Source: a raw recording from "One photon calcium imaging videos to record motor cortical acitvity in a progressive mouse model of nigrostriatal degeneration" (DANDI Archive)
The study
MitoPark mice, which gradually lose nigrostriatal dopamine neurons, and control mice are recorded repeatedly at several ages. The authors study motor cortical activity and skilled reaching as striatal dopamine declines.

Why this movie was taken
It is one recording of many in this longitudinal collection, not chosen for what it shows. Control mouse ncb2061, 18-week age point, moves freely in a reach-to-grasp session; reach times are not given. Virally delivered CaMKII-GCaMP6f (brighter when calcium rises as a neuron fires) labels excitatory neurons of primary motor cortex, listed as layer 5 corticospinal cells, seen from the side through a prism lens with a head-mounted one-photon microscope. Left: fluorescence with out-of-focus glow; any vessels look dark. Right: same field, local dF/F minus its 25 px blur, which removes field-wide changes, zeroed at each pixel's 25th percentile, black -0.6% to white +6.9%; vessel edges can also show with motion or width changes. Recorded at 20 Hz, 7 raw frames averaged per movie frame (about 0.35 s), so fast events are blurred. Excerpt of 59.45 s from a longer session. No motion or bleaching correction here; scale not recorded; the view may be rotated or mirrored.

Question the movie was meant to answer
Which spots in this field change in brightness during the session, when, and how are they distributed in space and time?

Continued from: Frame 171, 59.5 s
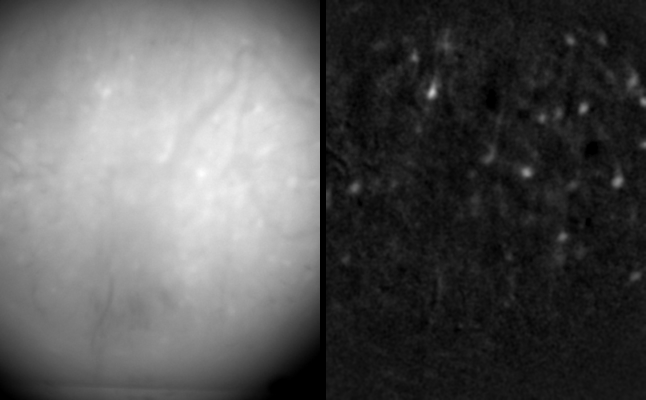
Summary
Motor cortical excitatory neurons, listed as corticospinal, admit calcium when they fire, and GCaMP6f reports a smoothed record of that spiking. In this control mouse a changing minority of neurons was active, and the strongest members turned over within seconds. Activity began in two flank groups (0.0 s), shifted between neighbours, and spread across both flanks by 12-18 s. It dispersed around 19-25 s, gathered around a few sustained neurons from 28 s, and was broadest at about 31-35 s. A local row in the denser group fired together at 33.6-34.3 s, and three neurons between the flanks climbed together by 37.4-38.1 s, while the tissue was also moving slightly. Activity contracted by 43 s, rebuilt by 44.8 s, sank to a lull between about 49.5 and 52.5 s, and recovered before thinning at 59.5 s. Thin parallel processes brightened with several somata, consistent with apical dendrites. Shared input with cell-specific drive probably explains onsets that are shared but durations that are not; no input was recorded. Typical events halved in about 1 s, so a slow decline alone does not show continued spiking.

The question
The movie answers this partly. Of about 200 sites that flashed, some probably sharing a cell or process, roughly a third lay in the sparse half, where they were active less of the time; the rest were mostly in the two flank groups, the gap between them and the lateral edges. The number active at once swung from 5 to 41, more than independent timing would give, even when frames with motion were left out. Correlation was clear only between sites within about one and a half soma widths, where optical overlap contributes. Some neighbours rise together (34.6 s, 38.1 s), while others alternate (13-15 s, 18.2-20.6 s). Spots visible in raw fluorescence are the most secure. Tissue shifts, always under a tenth of a soma's width, out-of-focus glow, overlapping cells and 0.35 s averaging leave faint spots, cell counts and exact onset order uncertain. Without reach times, no activity can be assigned to reaching.

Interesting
1. Single neurons recur, but a whole ensemble probably does not. The denser group's leader and an edge neuron strong at 18.2 s are active again at the same places at 58.8 s; the opposite-flank neuron then lies about one soma width from the earlier one and is probably a different cell, and the overall patterns match only weakly. This could reflect a repeated movement or chance. Confidence is fairly high for the two sites, low for an ensemble. Test with motion-corrected traces from the full session, shuffled controls and video.

2. Close neighbours switch between alternating and firing together. On the opposite flank one neuron appears to hand over to an overlapping one at 13-15 s. Two denser-group somata part at 18.2-20.6 s, then peak together near 22.0 and 24.5 s. An opposite-flank leader lasted from about 28.3 to 33.6 s. Changing combinations of input could explain this. Confidence is fairly high for the timing, low for the mechanism. Test with two-photon imaging or electrophysiology plus input silencing.

3. A source in the denser group, bright in raw fluorescence at 0.0-34.6 s, sinks below its own baseline from about 56 s, as does one in the gap, before motion returns at 59.5 s. Ongoing firing may have paused, perhaps through inhibition, but a focus change could also dim them, and the baseline is each spot's 25th percentile, so a regularly active cell should spend time below it. Confidence is low to moderate. Test with motion-corrected traces and recordings of inhibitory neurons.

